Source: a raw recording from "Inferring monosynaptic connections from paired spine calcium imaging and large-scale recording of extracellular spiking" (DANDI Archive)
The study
Neurons from embryonic Wistar rat cortex are grown on high-density microelectrode arrays of 26,400 electrodes. Calcium in dendrites and spines is imaged while about 1,000 electrodes record spiking across the network, to ask whether the neuron driving a given spine can be identified by matching its calcium signal to the spike trains.

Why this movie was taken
It is one recording of many in that collection, from culture 2282, and was not chosen for what it shows. Activity is spontaneous; no stimulus or drug is recorded. One plane is imaged by spinning-disk confocal at 7.3 frames/s with an unnamed fluorescent calcium indicator (brighter when calcium rises). Left: fluorescence, fixed contrast, gamma 0.6. Right: same field, dF/F against each pixel's 25th percentile in this clip, black -1.5% to white +14%; camera offset was not removed, so true changes are understated. The clip is an excerpt of 43.43 s (160 frames, about 0.27 s apart), two raw frames averaged per frame, pixels binned 2x2. Motion and bleaching are not corrected. A faint regular grid, if visible, is the electrodes. The 132 sorted units recorded simultaneously are not shown and need not be the cells in view. Scale not recorded.

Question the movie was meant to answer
Does calcium change in the cell bodies, dendrites and spines in view during spontaneous activity, and if so where and when?

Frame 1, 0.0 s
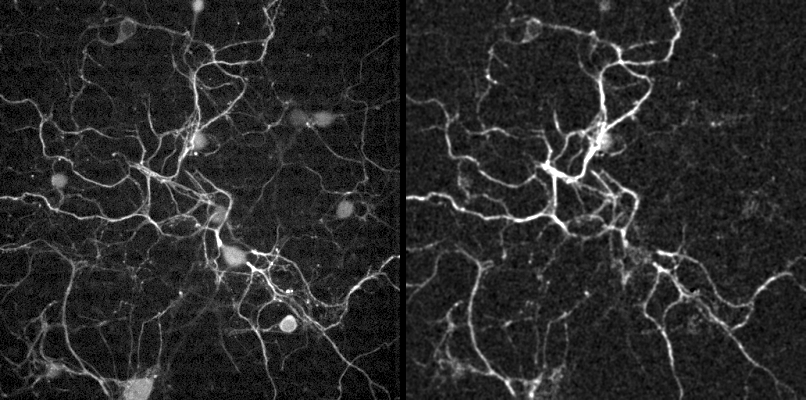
This is a flat network of rat cortical neurons, with cell bodies sending out long branching dendrites that receive synapses from axons of neighbours, many probably out of view. When a neuron fires, back-propagating action potentials open voltage-gated calcium channels along its dendrites. At single spines, glutamate can admit calcium through NMDA receptors. Pumps and exchangers then clear it over hundreds of milliseconds to seconds. In cultures like this, recurrent excitation commonly gathers spiking into network-wide bursts separated by quiet periods. The recording asks whether calcium rises across whole arbors, as firing would produce, or in isolated spines, as single inputs would.

The clip opens with calcium already raised: dendrites of several central, upper and lower arbors stand well above their own low level along nearly their whole length, so this is cell-wide activity rather than local synaptic input. Several arbors are up together, which suggests a shared burst, though its onset is not seen. The somata change less, one near the central trunk being moderately raised, probably because thin dendrites have more membrane per volume. Several well-labelled round somata on the right and below barely differ from baseline, so those cells appear silent or unresponsive, and bleaching alone is an unlikely explanation for the dendritic signal.

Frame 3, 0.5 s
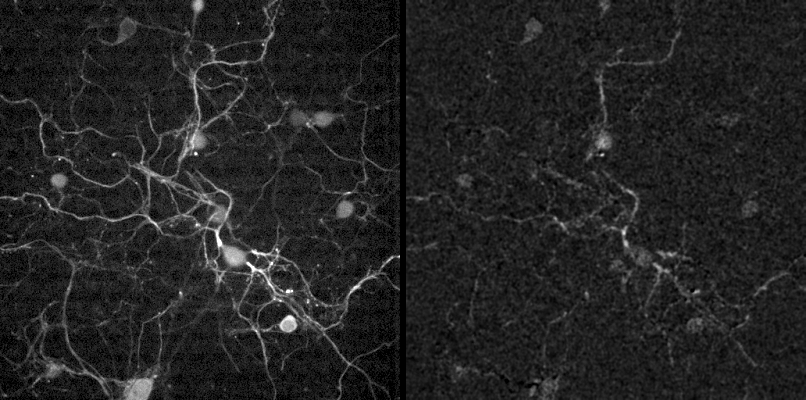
The neurons are clearing the calcium left by the burst, and no new firing replaces it. Within about half a second nearly every raised arbor falls close to its own low level, with upper, central and lower cells declining together, which supports a shared event that has ended. Fine branches lose their signal first, while the thick dendrite above the central soma and the stems near the lower central cell keep a residue. Thin processes have more membrane per volume, so pumps and exchangers probably empty them faster.

The somata lag behind: the upper-left cell body brightens at 0.3 s as its dendrites fade, then dims, and the central soma outlasts most of its branches. This fits slower filling and emptying of a large cytoplasm, perhaps with a few late spikes.

Calling the round somata on the right and below silent was too firm, since several remain faintly above baseline; weak, slow calcium or early bleaching could explain that.

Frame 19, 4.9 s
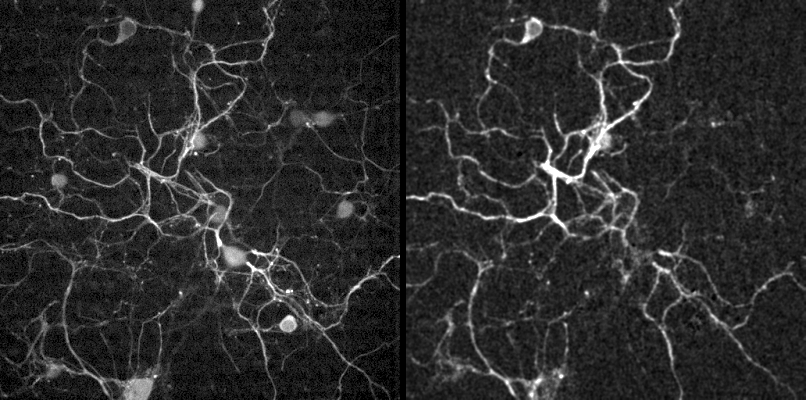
The network reaches a full burst at 4.9 s, after several smaller, separate events rather than one steady build-up. The arbor beside the central soma rises faintly at 1.4 s, then joins a weak shared event at 2.2–2.5 s that also takes in the vertical dendrite and the left, lower-left and lower-right arbors. At 2.7 and 3.6 s its diagonal dendrite and forked branches stand out more by themselves, with a small rise in the central soma. Small, arbor-wide rises like these suggest one or a few spikes in that cell, rather than input to single spines. The vertical dendrite is weaker then, so it may belong to a different neuron.

At 4.1 s upper-left, central, left and lower arbors fire together and the upper-left soma brightens, but by 4.6 s nearly all dendrites have emptied. The full burst then fills them along their whole length within one frame interval, next to a peak in the array-wide spiking at 4.8 s. This fits recurrent excitation drawing many cells in at once, with repeated spikes adding calcium faster than pumps remove it. Because the network falls quiet just before, the central arbor's earlier activity is not shown to have triggered it; shared input is equally possible. The upper-left soma rises strongly, but the right-hand somata barely change, so participation or indicator response is uneven.

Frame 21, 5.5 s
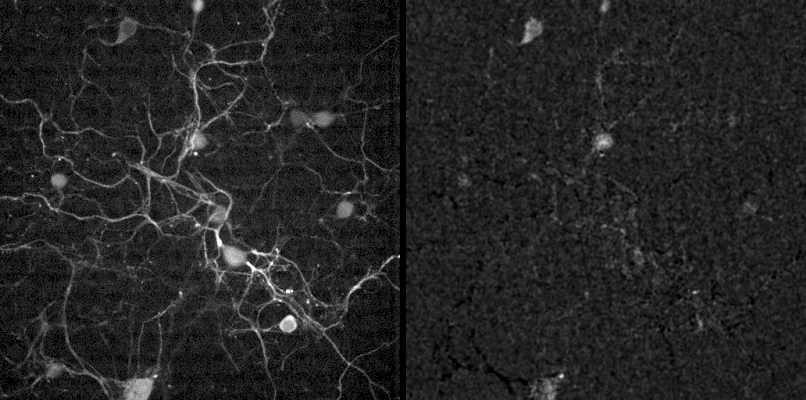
The burst has ended, and the neurons clear their dendritic calcium within about 0.6 s. Arbors in all regions have dimmed sharply by 5.2 s and are almost at their low level by 5.5 s. A shared decline without a plateau suggests that firing stopped in many cells at nearly the same time, probably because synaptic depression and spike-triggered potassium currents ended the recurrent excitation.

The somata again lag. The central cell body is brighter at 5.2 s than at 4.9 s while its dendrites fade, and it remains raised at 5.5 s, as do the upper-left and bottom-edge cell bodies. This repeats the first burst's pattern and favours slow filling and emptying of a large volume over a few late spikes. The left and right round somata are faintly raised too, so a weak, slow response is possible.

Some lower-left dendrites dip below their reference level; this could be an after-burst undershoot, but a slight focus or position shift could also cause it.

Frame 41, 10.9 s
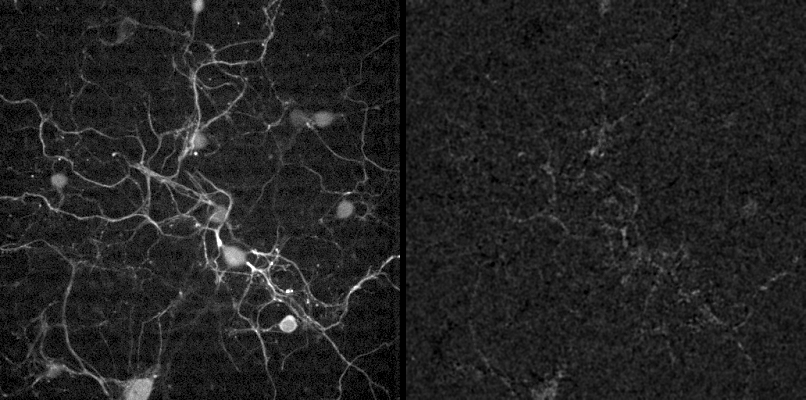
The central neuron fires largely on its own after the burst, then weaker, wider events follow. At 6.3 s calcium stands high through this cell's thick lower dendrite, forked left branches and looping diagonal dendrite, and its soma rises too, while most other arbors stay low and the array records no large peak of network firing. Such an arbor-wide rise fits back-propagating spikes, probably a short run of them, rather than input to single spines. As it clears at 6.8 s, the long left, lower-left and lower-right arbors become faintly raised instead, so other neurons fire out of step with it.

The central arbor is up again at 7.6 s, nearly alone, then at 8.2 s together with long left dendrites that were dark at 6.3 s and fainter upper-left and lower arbors. These intertwined left branches therefore probably belong to different neurons. At 9.0–9.3 s activity lies mainly in the central arbor, briefly with a lower-left dendrite, and at 9.6 s it widens into the strongest event of this stretch: central, vertical, left, upper-left and lower arbors fill together, just after a peak in array-wide spiking at 9.4 s. It is still weaker than the 4.9 s burst, perhaps because fewer spikes were fired or synapses were partly depressed. By 10.1 s the network is quiet, and only faint central and lower-right signal is present at 10.7–10.9 s. The central cell thus seems intrinsically excitable or strongly driven, without always recruiting its neighbours.

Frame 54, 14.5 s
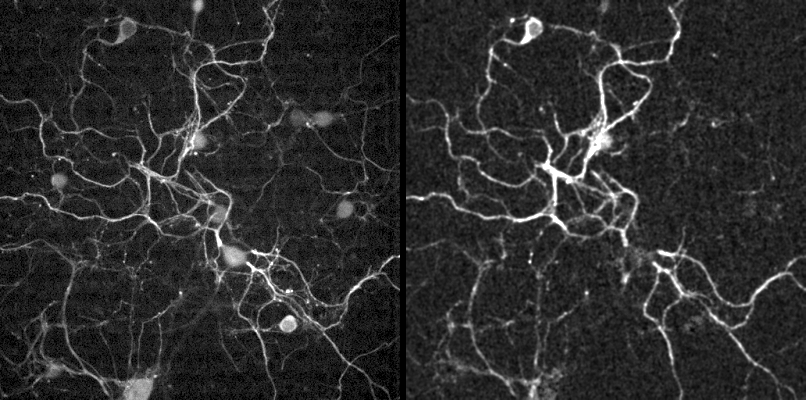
The network fires three bursts, at 11.5, 13.1 and 14.5 s, and clears its dendritic calcium in between. Each fills much the same upper, central and lower arbors and the upper-left soma, while the right-hand somata barely change. The same cells thus seem to be recruited through stable recurrent connections. The middle burst is the weakest and the last the strongest although the intervals are alike, about 1.4–1.6 s, so my synaptic depression explanation for the weaker 8.2 s event looks doubtful. The looping central arbor is ahead of the vertical dendrite before the first and last: it is already strong at 11.2 s, and it is up alone at 13.9 s before others join at 14.2 s.

By 12.0 s most branches are nearly empty, with a residue in the upper-left and upper central somata. These somata fade by 12.6 s and are raised again at 13.4 s as the tail of the 13.1 s burst. The upper central soma also gains a little at 13.9 s with the looping arbor, while the vertical dendrite is dark, which links it to that arbor. The lower-left dips recur at 12.0 and 13.4 s, which favours an after-burst undershoot over drift.

A few tiny spots near the left-hand branches stand out at 12.6–13.9 s. The clearest, a swelling on a thin process, has been brightening gradually since about 10 s and does not step up with the bursts. Slow local calcium is possible, but a slow change in focus or in the organelles it contains is equally so.

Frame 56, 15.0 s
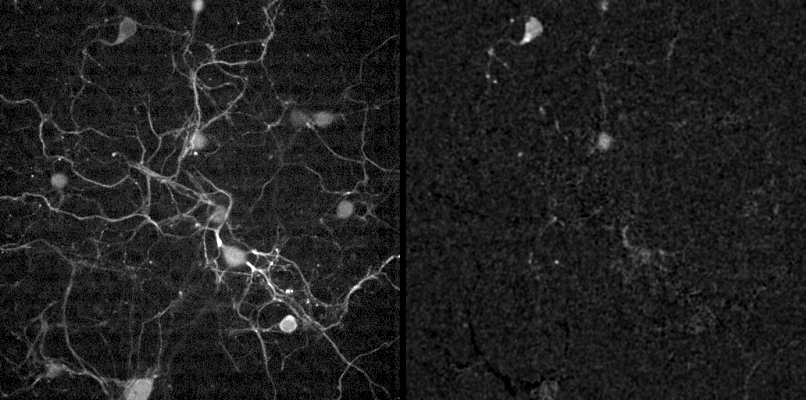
The neurons shut down this strong burst as they did the earlier ones, emptying their dendrites in about half a second. Upper, central, left and lower-right arbors all fall together: by 14.7 s the long thin left branches are faint while the thick trunk beside the upper central soma keeps a residue, and by 15.0 s almost all are at their low level. No new firing is evident, and this repeated, shared stop fits a common network mechanism ending the burst.

The upper-left and upper central somata stay clearly raised through 15.0 s, with weaker residue in the lower central cell and its stem, again consistent with slow clearance from large volumes. The upper-left soma even peaks at 14.7 s, after its dendrites have begun to fade.

A few tiny spots also stay brighter than the dendrites around them. The most prominent was already bright before this burst and hardly changes through it, so it is not leftover calcium from these spikes; a slow local signal or a change in focus or contents is more likely.

The lower-left dendrite drops below reference only at 15.0 s. Its recurrence still links it to bursts, but I favoured a calcium undershoot too strongly, since a slight burst-linked focus change could do the same.

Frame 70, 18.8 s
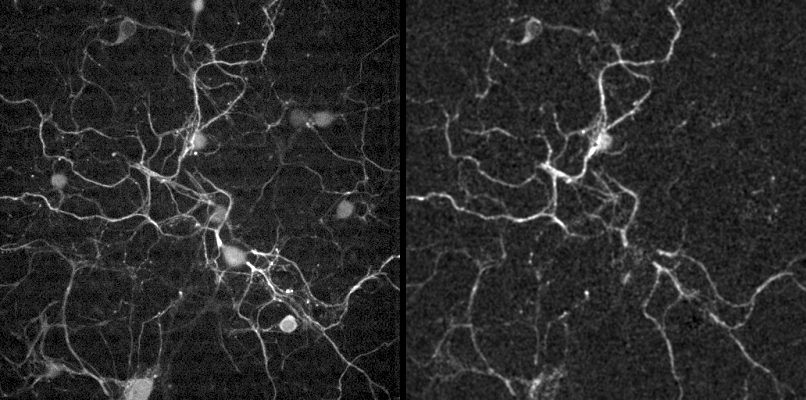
The network fires three more bursts, at 16.1, 17.5 and 18.6–18.8 s, with its dendrites emptied between them. At 15.8 s upper, left and central arbors are already filling, and at 16.1 s they peak with the upper-left and upper central somata strongly raised. Counting back to 11.5 s, bursts have recurred every 1.1–1.6 s, so my 3 s recovery interval was too long. Other cortical cultures, with inhibition blocked, also fire network-wide bursts in series about 1 s apart, which modelling there attributes to short-term synaptic facilitation and depression with slower adaptation (PMC3795681).

The same upper, central, left and lower arbors take part. The looping central arbor rises alone at 17.2 s with a little signal in the upper central soma, while the vertical dendrite stays at its low level until the 17.5 s burst. No such lead is visible at 18.3 s, before the larger burst. The lower-right dendrites are much weaker at 17.5 s than at 18.6 s, and the upper-left soma is still nearly dark at 18.6 s but raised at 18.8 s, so recruitment varies in strength and timing. The right-hand somata again barely respond.

Between bursts, at 16.9 and 18.3 s, central dendrites too fall below reference. Because the reference is a percentile, not true rest, this may simply be fuller clearance rather than an undershoot, though a slight focus change remains possible.

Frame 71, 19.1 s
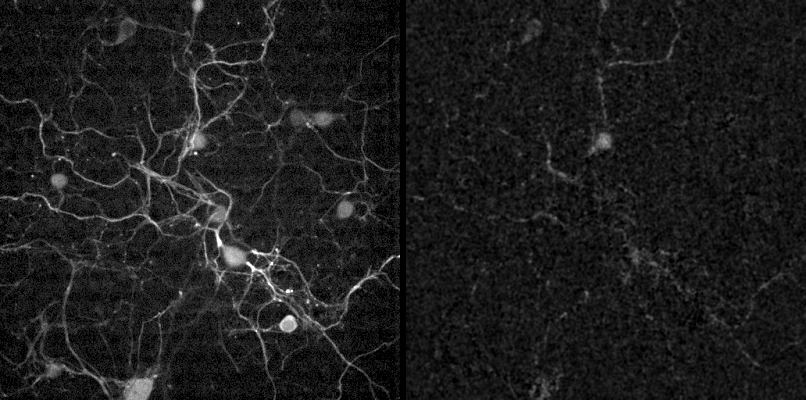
The neurons stop firing after the 18.8 s burst and clear most dendritic calcium within a single frame interval. Upper, left, central and lower-right arbors collapse together, again pointing to a shared end to firing and fast extrusion and buffering, seen through an indicator quick enough to follow them.

The upper central soma dims but stays clearly raised beside its nearly emptied dendrites, consistent with slow clearance from a large volume. The upper-left, lower central and bottom-edge somata hold only weak signal.

The dendritic residue is patchy. The vertical dendrite with its right-hand branch, and one short forked segment on the left, remain faintly raised, while the looping diagonal dendrite and much of the thick dendrite below the soma, brightest at the burst, are nearly dark. My rule that thin branches empty first is therefore too simple: local pump density, calcium load, differing reference levels or which neuron owns each branch could also matter. No isolated spine event stands out.

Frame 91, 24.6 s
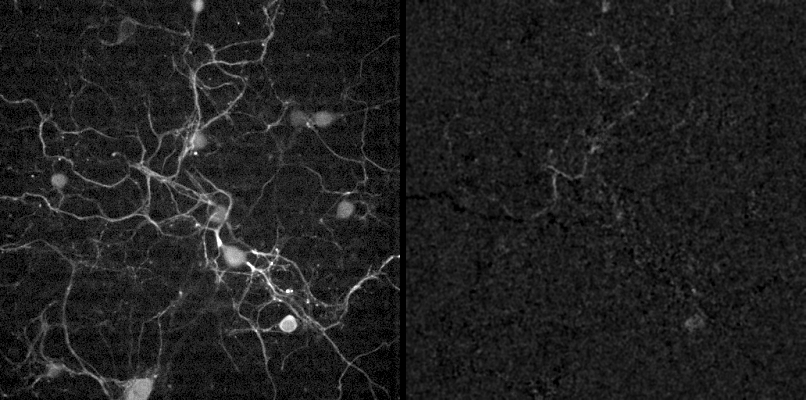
The network keeps firing, but more weakly and with changing membership, before falling quiet again. By 19.9 s the dendrites are empty and the upper central soma has lost its residue. At 20.2–20.5 s a modest event fills the central and long left arbors and, strongly, the upper-left soma, which still holds faint calcium at 21.0 s. At 21.3 s the vertical, long left and lower-right dendrites rise faintly while the looping arbor lags, again as separate neurons would.

At 22.4 s the central arbor rises strongly through its diagonal, looping and thick dendrites, with its soma, and with weaker vertical, left and lower arbors; by 22.7 s this is fading and the soma keeps a residue. At 23.5 s a second shared event spans the vertical dendrite, left branches and lower-right arbor, and only its tail remains at 23.8 s. Both follow peaks in array-wide spiking at 22.1 and 23.2 s. The spacing, roughly 1–2 s, therefore stays near the earlier pacing; what has dropped is the size of each event, probably because fewer neurons join or each fires fewer spikes.

At 24.6 s the looping path and its left fork are raised again, while the vertical dendrite stays dark. This supports two intertwined neurons.

The bright lower-right soma becomes faintly raised from 21.3 s and stays so between events, perhaps slow calcium or a slight change in focus.

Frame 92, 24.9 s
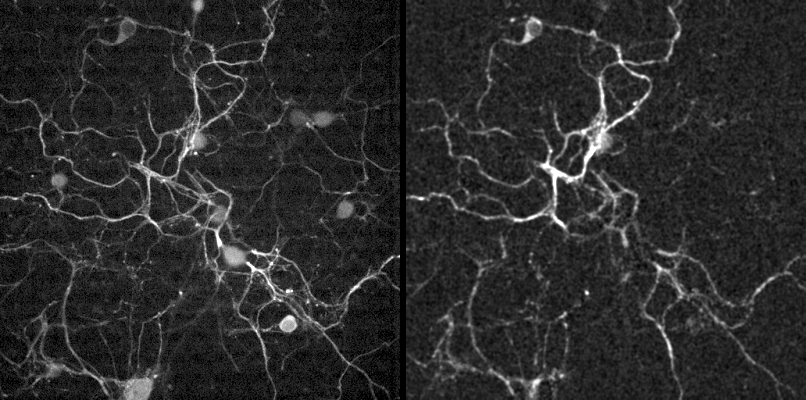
The network ignites into another full burst, and here its onset is caught within one frame interval. At 24.6 s only the looping central arbor was faintly active; by 24.9 s calcium is high along upper, left, central and lower-right dendrites, with weaker lower-left branches. Recurrent excitation probably recruited these cells in under 0.3 s, their back-propagating spikes opening calcium channels throughout each arbor. The looping arbor leads again, as before 11.5, 14.5 and 17.5 s, but it has also been active without an immediate burst and some bursts began without it, so it may simply be an excitable early responder rather than the trigger.

The somata are filling more slowly. The upper-left cell body is brightest at its rim and dendrite base, its centre darker, as expected if calcium enters at the membrane and reaches the nucleus late. The lower central soma stays dark while nearby dendrites rise. The bright lower-right soma gains nothing clear, so its faint earlier rise was probably not burst-related calcium.

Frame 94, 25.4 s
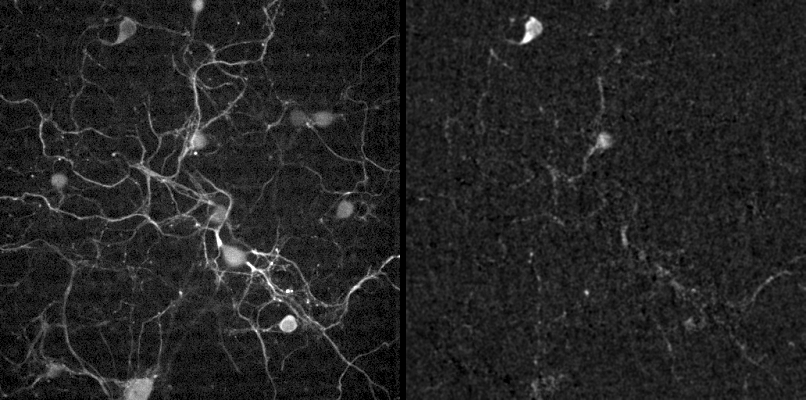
The burst lasts through at least two successive frames, then firing stops and the dendrites clear most of their calcium in under 0.3 s. At 25.1 s the arbors are still strongly raised, but not in step: lower-right dendrites have gained signal while the looping diagonal dendrite, active before the others, has begun to dim. By 25.4 s only faint traces remain, again consistent with a shared stop and rapid extrusion.

Calcium is meanwhile still spreading through the somata. The upper-left cell body, rim-bright at 24.9 s, fills by 25.1 s and stays bright after its dendrites fade, supporting entry at the membrane followed by slow diffusion inward and slow clearance. The upper central soma brightens, then dims more than the upper-left one.

Its residue runs faintly into the vertical dendrite above and the thick dendrite below, while the looping path is dark. Residue alone does not settle which dendrites it owns, because neighbouring branches clear at different speeds. Its rises are a better guide: at 6.3 and 17.2 s it brightened with the looping and thick dendrites while the vertical one stayed weak, so it more likely belongs to the looping arbor.

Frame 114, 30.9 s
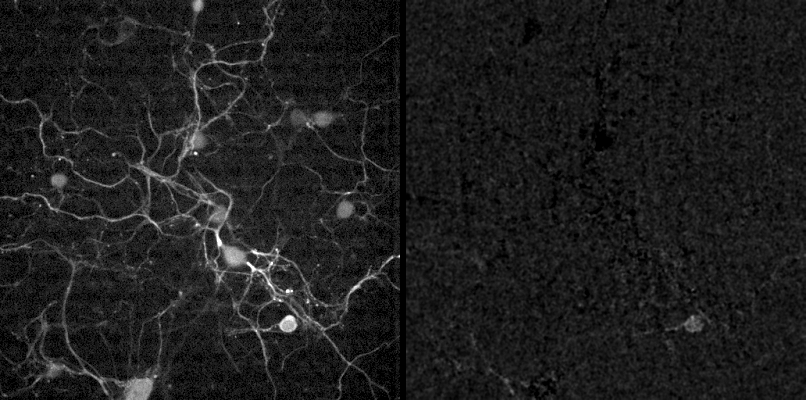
The network returns to quiet after three further shared events, two weak and one strong but incomplete. At 26.8 s weak calcium spans the central, vertical and long left dendrites. At 27.3 s a faint rise runs along the looping dendrite while the vertical one lies below reference, again separating the two intertwined neurons. At 27.9 s a second weak event fills the central and left arbors, with fainter lower arbors and the upper-left soma, and is fading by 28.1 s. At 28.7 s the order reverses: the vertical dendrite begins to rise while the looping arbor and upper central soma are still below reference, so the looping arbor does not lead every burst. At 29.0 s the upper, central, left and lower-right arbors fill strongly, but the upper-left soma stays dark and the lower-left dendrites are weak. Those cells had either not yet joined or stayed out, so recruitment varies more than I suggested.

By 30.0 s the dendrites are empty. The upper central soma lies below reference then and through 30.9 s, joined by the upper-left soma, as calcium clears without new firing. The dendrites move partly back toward reference, so a brief after-burst undershoot remains possible.

The bright lower-right soma, whose faint signal had faded by 30.0 s, rises again at 30.9 s with its short process and with no burst: perhaps its own activity, though a focus shift could mimic this.

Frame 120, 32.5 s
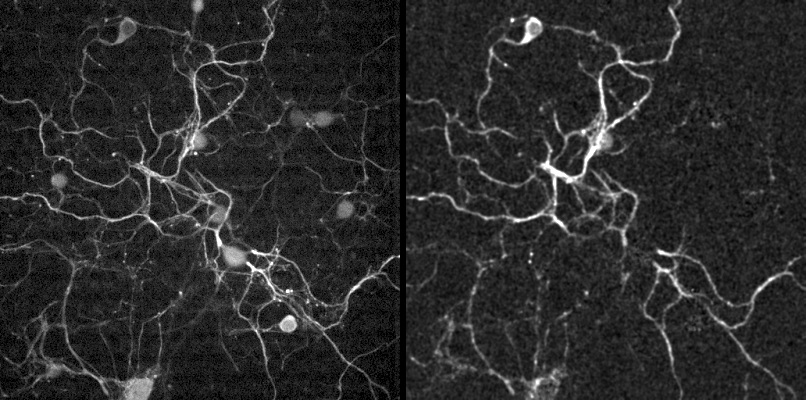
The network fires twice more, with the first event weaker and a second full burst about 1.4 s later, close to the earlier pacing. At 31.1 s central, left, lower-left and lower-right arbors fill, but the upper-left soma barely responds. By 31.4 s only traces remain, and by 31.7 s the dendrites are empty. The second burst builds in two steps: at 32.2 s the looping diagonal dendrite and left branches rise weakly while the vertical one lags, then at 32.5 s nearly all arbors are strongly filled. The upper-left neuron now joins, its rim bright around a darker centre, again consistent with calcium entering at the membrane.

At 32.0 s the upper central soma and nearby thick dendrites fall below reference only 0.9 s after firing, so this needs no long silence. The lower-right soma's faint rise fades by 32.0 s, out of step with the bursts; its cause remains unclear.

Tiny spots on the diagonal dendrite exceed the adjacent shaft at 32.2 s, suggesting local synaptic calcium, though small compartments may simply fill more.

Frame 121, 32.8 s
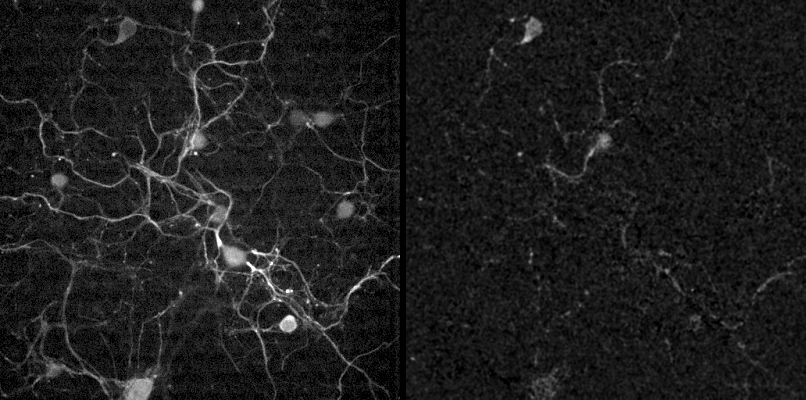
The neurons end the burst together and clear most of their dendritic calcium within one frame interval, as after earlier bursts. Upper, left, lower-left and lower-right arbors all fall to faint traces, so firing probably stopped network-wide while pumps and buffers outpaced any remaining entry.

Calcium stays longest in the larger compartments. In the upper-left cell body both zones are now dimming, but the rim has lost more than half its signal and the centre only about a third, so the centre is left slightly brighter than the rim. The core thus empties more slowly than the layer under the membrane, as extrusion at the surface and slow diffusion from the nucleus would produce. The upper central soma remains raised, and its residue runs continuously into the thick curved dendrite below, with a fainter trace in the vertical dendrite above. The looping diagonal dendrite is nearly dark beyond a short stretch beside the soma. The continuous residue supports the thick dendrite as this soma's stem; it says little about the diagonal and vertical branches, which may simply clear at different rates.

One tiny spot among the left branches stays bright, but it was rising before the burst and hardly changes across it. A slow local signal unrelated to these spikes, or a change in focus or contents, fits better than delayed calcium.

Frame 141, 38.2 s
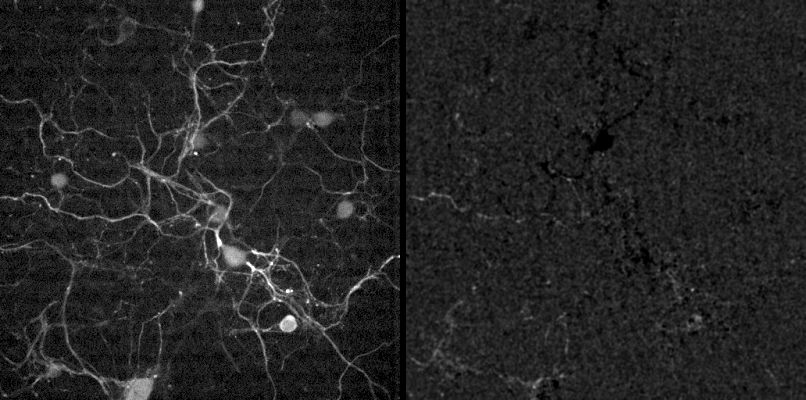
The network fires three moderate events with different members, then falls silent. At 34.1 s the central neuron fires largely by itself: calcium fills its looping diagonal dendrite, thick curved dendrite, left fork and soma, with weaker upper-left signal and almost none in the lower-right arbor. At 35.2 s the event is wider, including the vertical, long left and lower-right dendrites; by 35.5 s the looping and curved dendrites fade last and the soma peaks. At 36.1 s the partners swap. The vertical dendrite with its right-hand branch, the lower-right arbor and the upper-left soma are strongly raised, while the looping dendrite is near reference and the central soma gains nothing. This follows the largest array-wide spiking peak of this stretch, at 35.8 s, so a network burst can largely pass the looping neuron by, perhaps because it is still refractory.

These swaps settle ownership better than residues do: the soma rises with the looping and curved dendrites and not with the vertical one, so it most likely belongs to the looping arbor.

From 36.6 s the central soma and most central dendrites sink below reference together, showing how much calcium the frequent earlier firing had left in the reference level. Part of the soma's sink is a slow loss of fluorescence through the clip, to which bleaching may contribute. The looping arbor flickers alone at 37.7 s, and at 38.2 s long left and lower-left dendrites rise faintly, suggesting other neurons firing.

The left-hand spot dims from about 34.4 s onward without following any of these events, so slow local calcium or a change in focus or contents remains possible.

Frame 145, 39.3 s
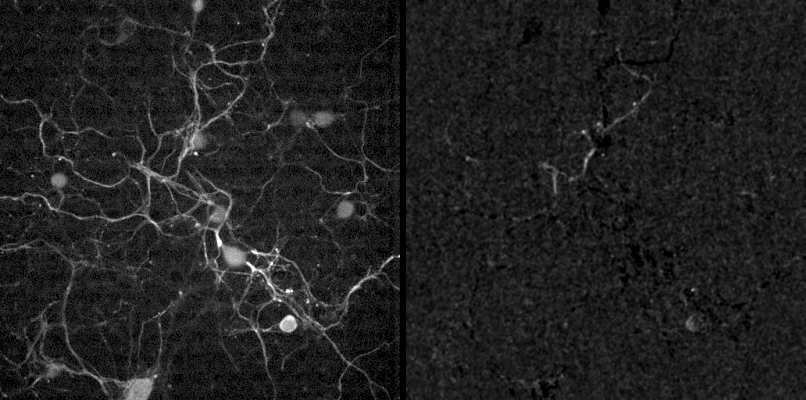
The looping central neuron starts firing again without its neighbours. The left and lower-left neurons clear their faint calcium by 38.5 s, when the looping and vertical central dendrites both lie below reference. The looping path returns to reference at 38.8 s, rises faintly at 39.1 s and strengthens by 39.3 s through its diagonal dendrite, curved lower dendrite and left fork. This stepwise, arbor-wide rise fits a few back-propagating spikes. The vertical dendrite and its right-hand branch stay low, probably cleared by silence, since movement would hardly spare the intertwined loop.

The active branches converge on the upper central soma, which is still low but less dark at 39.3 s while the vertical dendrite remains empty. This fits slow filling of the looping neuron's own cell body.

Beads beside the soma and on the diagonal dendrite exceed the shaft at 39.1 s. They may be spines receiving input, or small compartments filling more. The lower-right soma's faint rise persists independently.

